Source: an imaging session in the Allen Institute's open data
# A motor cortex circuit that wound down, and one cell that answered light aimed at six

A mouse was offered water for activating one neuron in its motor cortex. The neuron was already busy enough to earn the water, and it never improved. Over thirteen minutes the circuit around it slid out of its working state. A tightly correlated group of neighbours dropped out for longer and longer spells, one cell that preferred rest grew more active, and finally the rewarded neuron itself went nearly silent.

Later, a laser fired a mostly different set of cells in the same patch, one at a time. Few had a visible effect on any other. One cell, however, answered light aimed at six of the fourteen tested, through either synapses or stray light.

## The circuit and the experiment

The cells lie about 120 micrometres deep in primary motor cortex, near the top of layer 2/3. Here excitatory pyramidal cells and inhibitory interneurons combine local input with signals from the thalamus and other cortical areas. The mouse was an eight-month-old female, head-fixed in a tube. She carried the light-gated channel ChRmine and a calcium indicator in neurons that had expressed the glutamate transporter VGLUT2. A virus added a second indicator, jGCaMP8s, to neurons generally, so the recorded cells may be excitatory or inhibitory. Activity is given as ΔF/F, the fractional rise in brightness: 1.0 means a doubling.

Thirty hand-picked cells were watched for three minutes of rest and then through 82 trials. On each trial a sound opened a ten-second window. One cell, the conditioned neuron, drove a water spout toward the mouth whenever its brightness passed a threshold, and the spout's arrival counted as a hit. From trial 27 the experimenter made the task harder by halving the spout speed that a given activity produced. In other work with this task, mice typically raise the conditioned neuron's activity within tens of trials, while most neighbours change little (Daie et al., 2026, preprint).

The session ended with half an hour of targeted light stimulation of 19 cells, only two of which belonged to the first thirty. Cell positions and body movements were not available, so neither distance nor movement can be tied directly to any cell.

## The conditioned neuron had little to learn

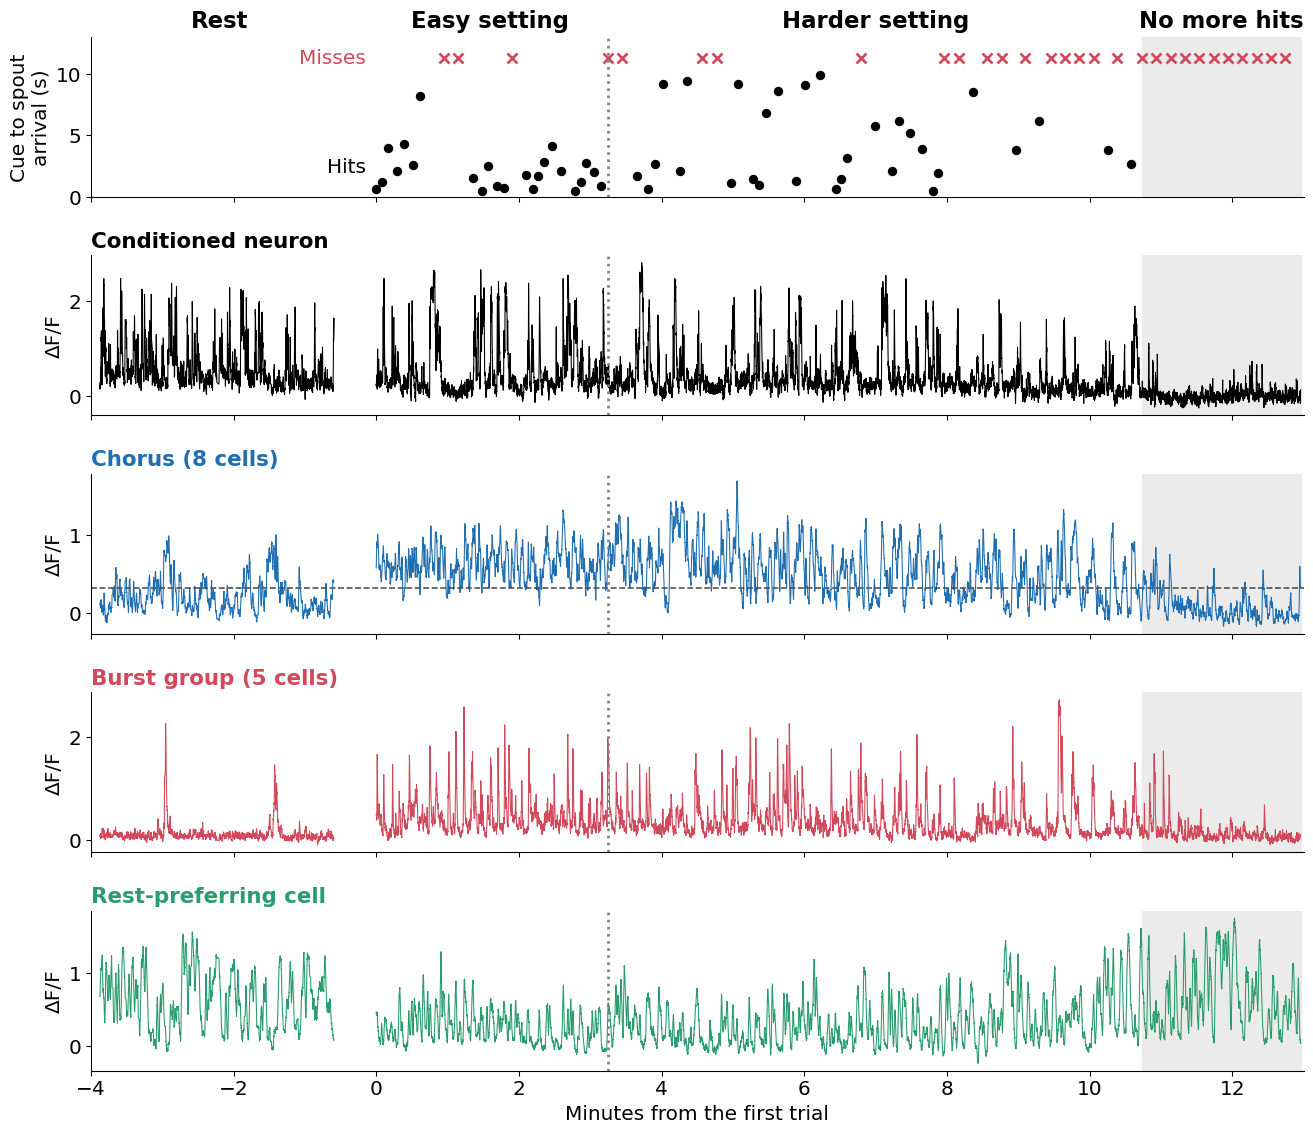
The mouse hit on 23 of the 26 easy trials and 25 of the next 30. The median wait for the spout grew from 1.8 to 2.7 seconds. She then hit on only 5 of 15 trials, and on none of the last 11.

The early success needed no skill. At rest the conditioned neuron already produced 14.6 bursts a minute, counting rises of at least 80% over its baseline. It produced 12.9 a minute on the easy setting and 12.3 over the next 30 trials. Its resting activity, played through the same rule, would have won 97% of easy trials and 91% of hard ones. Allowing for its slightly brighter baseline at rest lowers these to 90% and 86%, about what the mouse achieved. Its mean activity showed no trend over the first 56 trials (rank correlation −0.04).

Signs that the neuron responded to the task were slight. Its bursts were larger on easy trials than at rest, 1.6 against 1.3 ΔF/F, but they rose from a lower baseline to about the same peak brightness. They brought the spout a little sooner than randomly timed trials would have, 3.0 against 3.8 seconds on average, a borderline advantage that was gone on the harder setting. The neuron often stayed active while the mouse drank, when activity earned nothing.

A plausible reason for the lack of learning is that reward hardly depended on doing anything new. A cell that bursts every four or five seconds fills a ten-second window by chance, leaving little difference between good and bad attempts for plasticity to work on.

## Two groups existed before the task, and the task turned them up

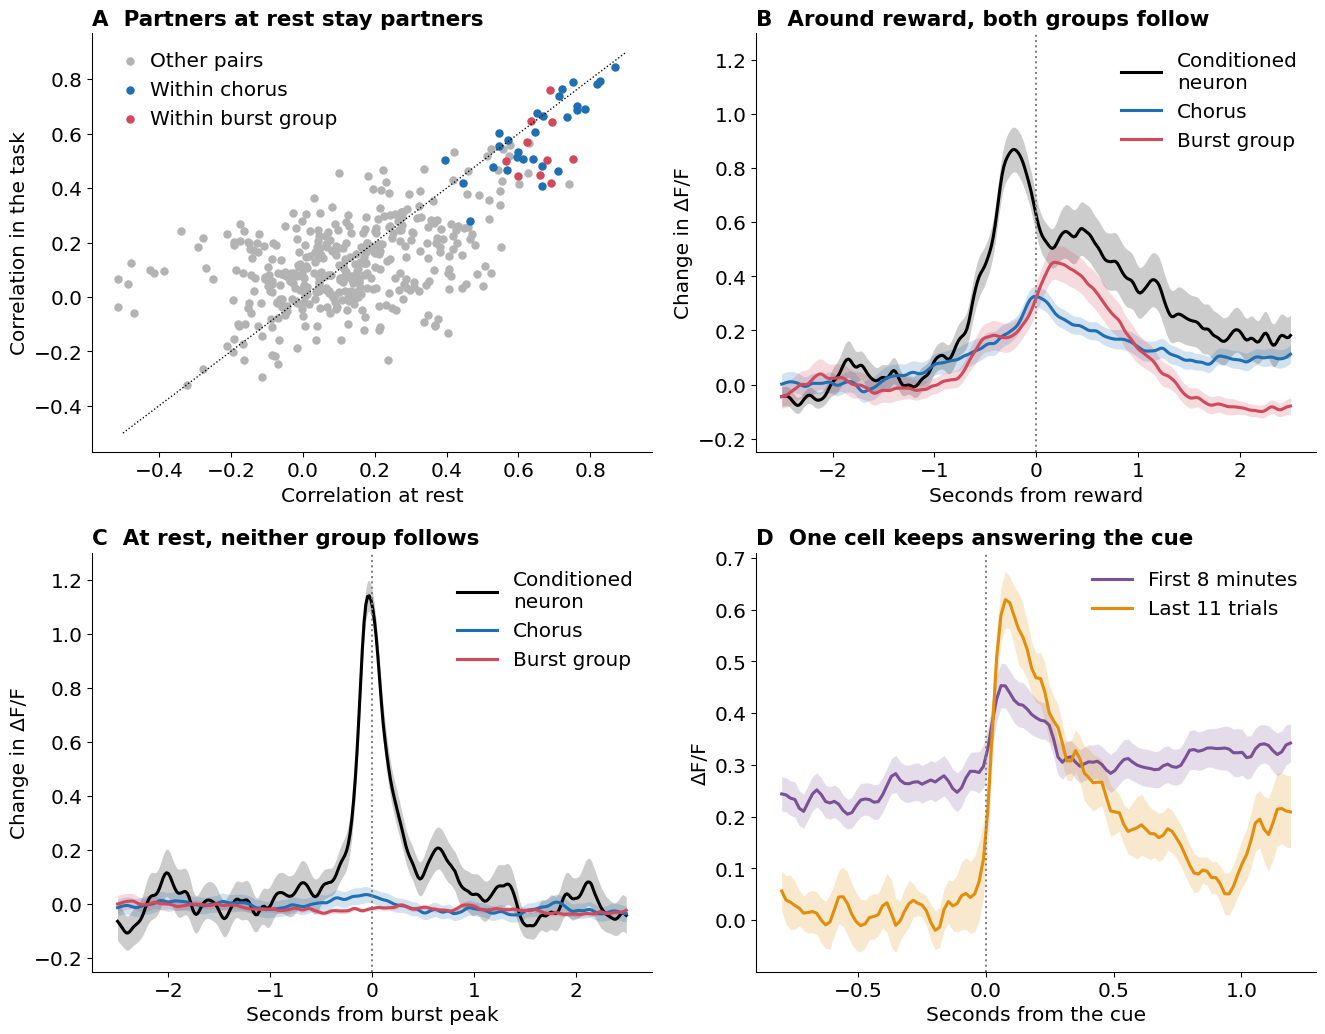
At rest, two groups stood out among the thirty cells. Eight cells, here called the chorus, were continuously active and rose and fell together. Five others, the burst group, were nearly silent except for two brief, large, shared bouts. The conditioned neuron belonged to neither. At rest its correlation with the chorus was −0.02.

Both groups held together once work began (panel A). The mean correlation between chorus members was 0.65 at rest and 0.60 over the first 56 trials, when the median for all pairs was only 0.13. In the burst group it was 0.66 and 0.54, the resting value coming almost entirely from the two bouts. Both bouts coincided with surges of the chorus, so the groups were partly linked at rest (0.32) and separated during the task (0.09). Across all 435 pairs, resting correlations predicted task correlations with r = 0.67, compared with 0.87 between the earlier and later parts of that working period.

What changed most was how much the groups were used. The chorus became about a third brighter, and the burst group now fired 9.5 times a minute. Of its 94 events over the whole task, 39% fell within three quarters of a second of a reward, against 12% expected by chance. Another 40% had no lick on the spout within a second, so it was not simply reporting water.

The chorus is unlikely to be a shared optical artefact. It did track small vertical shifts of the brain (r = 0.52), but allowing for measured motion lowered its internal correlation only from 0.62 to 0.57 on a one-second timescale. A glow across the whole field should also show in the most sparsely firing cells, and these followed the chorus only weakly (0.05 to 0.29).

Each group probably shares an input that the task engages more often. In visual cortex, several interneuron classes become more active when a mouse moves (Pakan et al., 2016). My guess is that the chorus consists of such interneurons, following arousal or movement, and that the burst group consists of pyramidal cells tied to a particular body movement. No marker confirms either identity.

## The wave around reward did not come from the conditioned neuron alone

Around reward, 18 of the 30 cells became more active and one became less active (p < 0.01 each). The peaks came in order (panel B). The conditioned neuron peaked 0.21 seconds before the water, as the task's rule requires. The chorus peaked as the water came, and the burst group 0.20 seconds later. Two seconds into drinking, the wave had largely passed.

This looks like a chain set off by the conditioned neuron, but its other bursts argue against that. Rewarded bursts were accompanied by rises of 0.24 ΔF/F in the chorus and 0.31 in the burst group. Around 48 bursts at rest, the changes were 0.00 and −0.01 (panel C). Fifteen task bursts that occurred away from any licking also failed to recruit either group.

The likelier route runs outside this patch of cortex. The neuron moves the spout, the mouse senses it and acts, and the resulting sensory and motor signals reach the neighbours. Both groups began to climb up to a second before reward, so a shared command may also contribute. Either way, the order of the peaks is poor evidence of local wiring.

## The working state eroded before the hits stopped

The chorus did not switch off at one moment. Its dips grew deeper and took up more time, while its peaks stayed high until near the end. Call it low when it falls below the midpoint between its working and final levels, the dashed line in the first figure. It was low for 6% of the easy period and 20% of the next 30 trials, when its swings widened but its average had not yet fallen. This rose to 47% over the following 15 trials and 88% over the last 11. At rest the figure had been 74%.

Scarcer rewards do not explain this alone. At a matched three to ten seconds after a reward, the chorus was low 6%, 25% and 59% of the time in the first three stages.

In the last 11 trials, 24 of the 30 cells were more than 10% dimmer than during the first 56, and the chorus was down by 33%. One cell went the other way and brightened by 32%. It had been similarly bright at rest, where it opposed the chorus (r = −0.52). Across cells, the final changes resembled the original differences between rest and work (r = 0.67). The circuit had largely returned to its resting pattern.

The conditioned neuron was a striking exception to that return. Although it had been lively at rest, it fell to 7.6 and then 3.6 bursts a minute, and its last bursts were small. The quiet state after work was therefore not the same as the quiet state before it.

Loss of focus does not account for the decline, since the chorus was still 33% dimmer at matched focal depth. Bleaching or fading background may contribute, because the baselines of the sparsest cells fell by 8 to 23%. Discounting that shared fall leaves about half the cells dimmer, and the chorus down by about 20%. The conditioned neuron's baseline also sank, taking it further from the fixed threshold. A steady baseline would have turned the 5 hits of the last 25 complete trials into about 11, the easy setting into about 9, and both together into about 15. Drift and difficulty thus explain part of the failure.

The most likely cause of the wider decline is a withdrawal of arousal or movement-related drive as the mouse became sated or discouraged. Consistent with a stiller animal, sideways brain motion roughly halved at the end. Two observations limit this reading. While the spout still arrived, she never refused water, always licking within about 0.3 seconds. And over that period the chorus was no higher just before successful trials than before failed ones. It described the slow drift of the session without predicting single trials.

## One cell kept answering the cue

Five of the thirty cells responded to the start cue while the mouse was still earning rewards. The clearest rose within about 50 milliseconds, and it did not fade with the rest of the circuit (panel D of the second figure). Its response grew from 0.14 ΔF/F during the first 56 trials to 0.45 during the last 11, and it appeared on every one of those 11.

The cell's level before the cue dropped from 0.24 to 0.02, while its level after the cue rose only from 0.39 to 0.47. Besides this quieter background, the previous trial mattered. Earlier in the task the response was already twice as large after a miss as after a hit, 0.29 against 0.13, and ten of the last 11 cues followed a miss.

News of each trial was thus still reaching motor cortex after the conditioned neuron had stopped delivering. This suggests a fast sensory or startle pathway that outlasts the drive sustaining the working state, though the evidence is a single cell.

## Light gave all-or-none responses, and two cells stayed bright

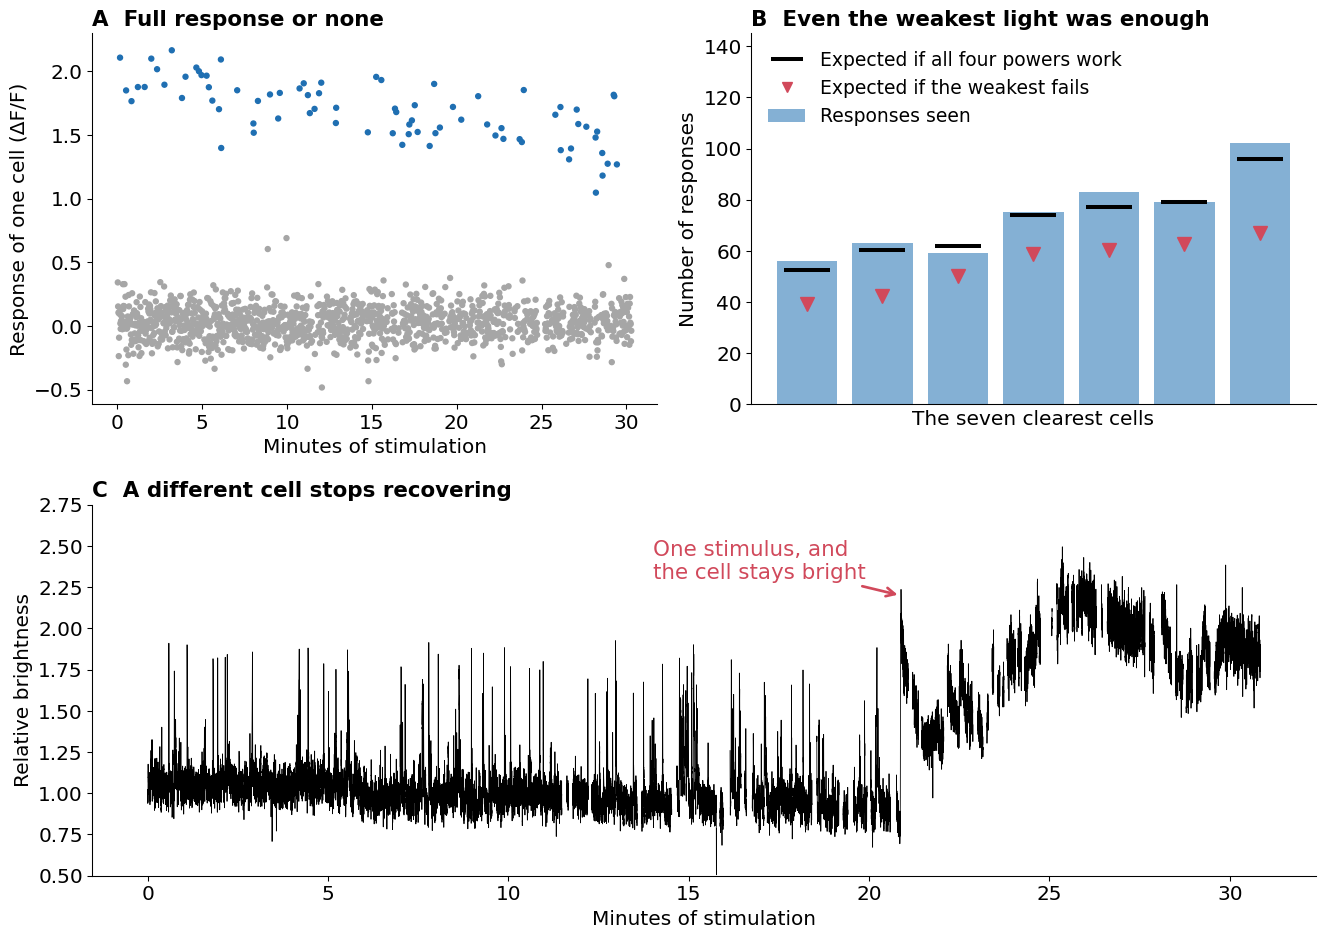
In the final half hour the laser delivered 1,611 brief stimuli, one every 1.13 seconds. Signal dropouts, the gaps in panel C, hid about 15% of them. The recorded conditions fit 19 targets, each at four power settings spanning a fourfold range. The order of stimuli was not available, so each target is inferred from which cell fired on the beat. Sixteen of the 19 cells had events locked to the rhythm set by the others, many of them small.

The seven clearest cells responded fully or not at all (panel A; grey points are presumably stimuli aimed elsewhere). Their responses were 0.9 to 1.9 ΔF/F, varied by only 12 to 17% within a cell, and fell by half in 0.2 to 0.3 seconds. Together they gave 517 responses. About 501 were expected if every visible stimulus aimed at them worked, and 380 if the weakest setting failed (panel B). In these seven, then, even the weakest setting seems to have produced a nearly full response. In the two cells also watched during the task, that response was about as large as their strongest natural bursts. The ceiling could lie in the channel, the cell's firing or the indicator.

Repeated stimulation may have had a cost. Responses in these seven cells shrank by a median of 16% between the first and last ten minutes, which bleaching could partly explain. Another cell responded normally 47 times. Then, 21 minutes in and within a tenth of a second of a stimulus, it doubled in brightness and stayed raised for the remaining ten minutes (panel C). It gave no further responses, where about 16 were due. A second cell was abnormal from the first minute, with plateaus lasting tens of seconds and few clear responses. It brightened gradually by 75%, while the other 17 dimmed by a median of 12%.

Sustained brightness suggests that these two cells could no longer clear calcium, perhaps because of injury from the light or from repeated strong depolarisation. Whether they recovered later is unknown.

## Light aimed at six cells reached one listener

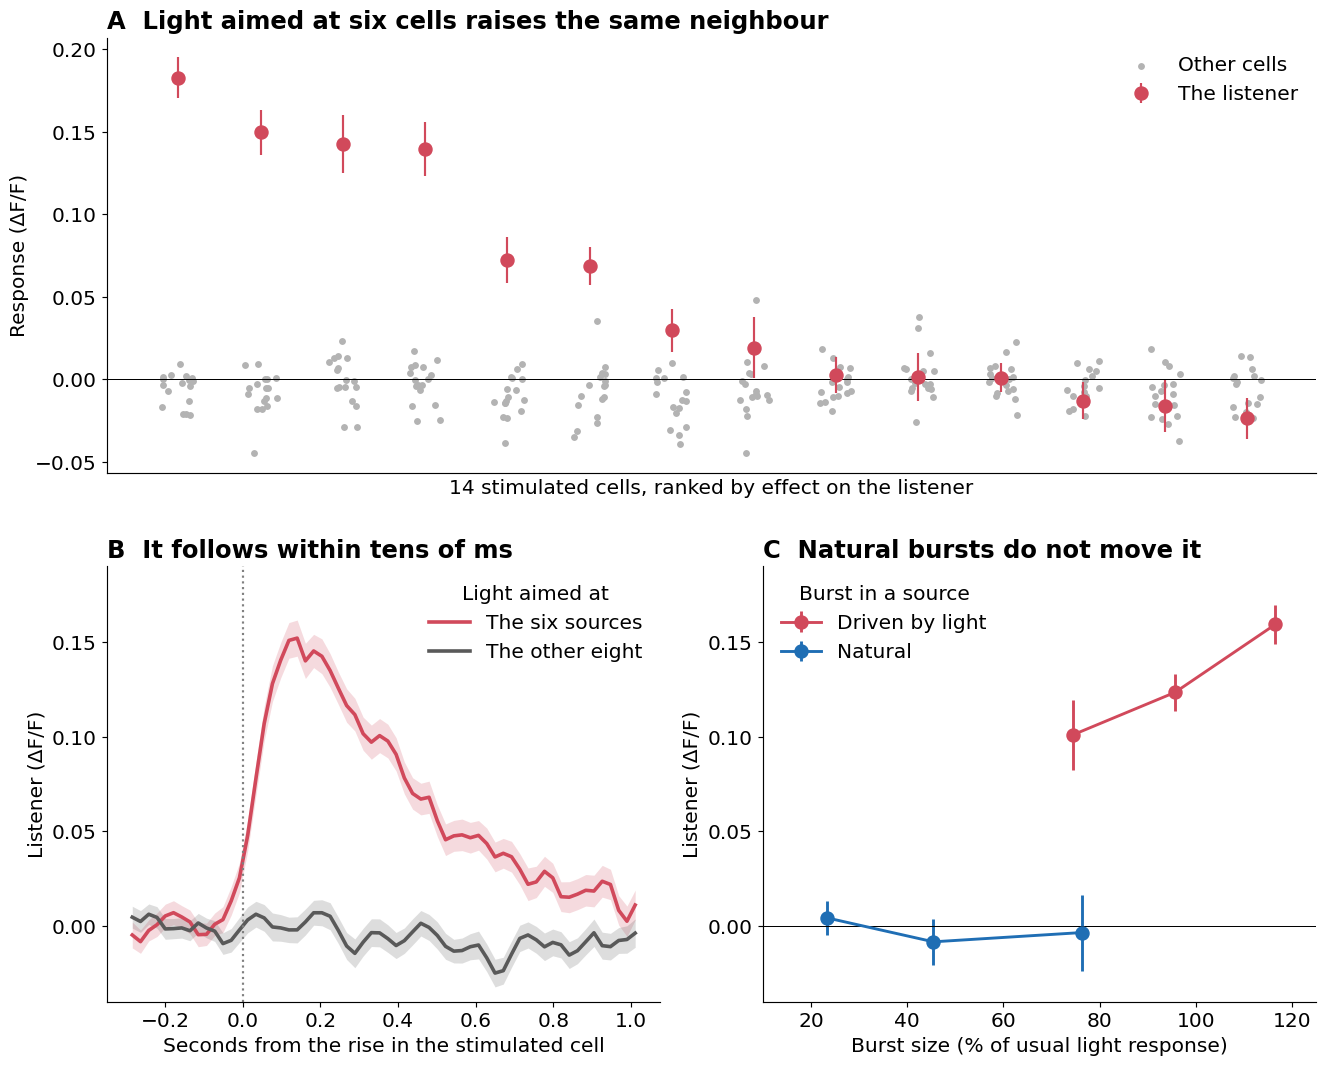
Fourteen cells responded clearly enough to serve as sources, giving 252 directed pairs with the other recorded cells. In 245 of these, firing one cell changed the other by less than 0.05 ΔF/F, and none of those changes was reliable. Weak inhibition, or excitation too small to cause spikes, would be hard to see.

One pair, left out of the figure, behaved quite differently. On 73 of the 82 occasions when one cell fired, its partner gave a large response of about 0.8 ΔF/F, with no measurable delay. The reverse did not happen. Stray light striking the partner or its dendrite is the simplest explanation.

The remaining six effects all landed on the same cell (panel A). This listener rose by 0.07 to 0.18 ΔF/F when any of six sources was fired, and by 0.00 on average for the other eight. Its preferences repeated between earlier and later stimuli (r = 0.90). They also held in a separate, aborted stimulation run, where the four strongest sources gave 0.21 and six ineffective ones gave 0.01. Unlike the stray-light pair, the listener lagged its sources, reaching half its response 29 milliseconds after they did (95% interval 17 to 39; panel B), little more than one imaging frame.

It was not merely picking up their fluorescence. During 209 natural events in the same six sources, typically 40% of the light-driven size, the listener changed by −0.01 ± 0.01. Proportional leakage would have given about 0.05. Yet even large natural bursts failed to move it (panel C). The 27 largest, averaging three quarters of the usual light response, gave 0.00 ± 0.02, whereas light-driven bursts of the same size gave 0.10 ± 0.02.

Two explanations remain. Synapses from pyramidal cells onto somatostatin interneurons strengthen during a rapid spike train, so one strongly firing cell can recruit them and thereby inhibit its neighbours (Obermayer et al., 2018). The listener could be such a cell, if light drives faster firing than a natural burst of equal brightness. Alternatively, it was itself on the target list and may be an excitatory cell carrying the light-gated channel. Weak stray light on its dendrites could then yield small, late responses, and would readily explain why only the laser worked. A study in visual cortex found that single pyramidal cells recruited very few neighbours and none of the identified interneurons (Meyer et al., 2018).

## What this circuit appears to do

In this one mouse, the large coordinated changes followed the animal's circumstances: starting work, getting water and ceasing to earn it. They played out through groups of cells that already existed at rest. Single-cell bursts, whether natural or forced, left no visible mark on most of the sampled neighbours.

My interpretation is that shared inputs set which groups are active here. No member of either group was among the light's targets, however, so connections within them remain untested. The conditioned neuron earned water with activity it already had. When that activity ebbed along with the working state, the rewards stopped.

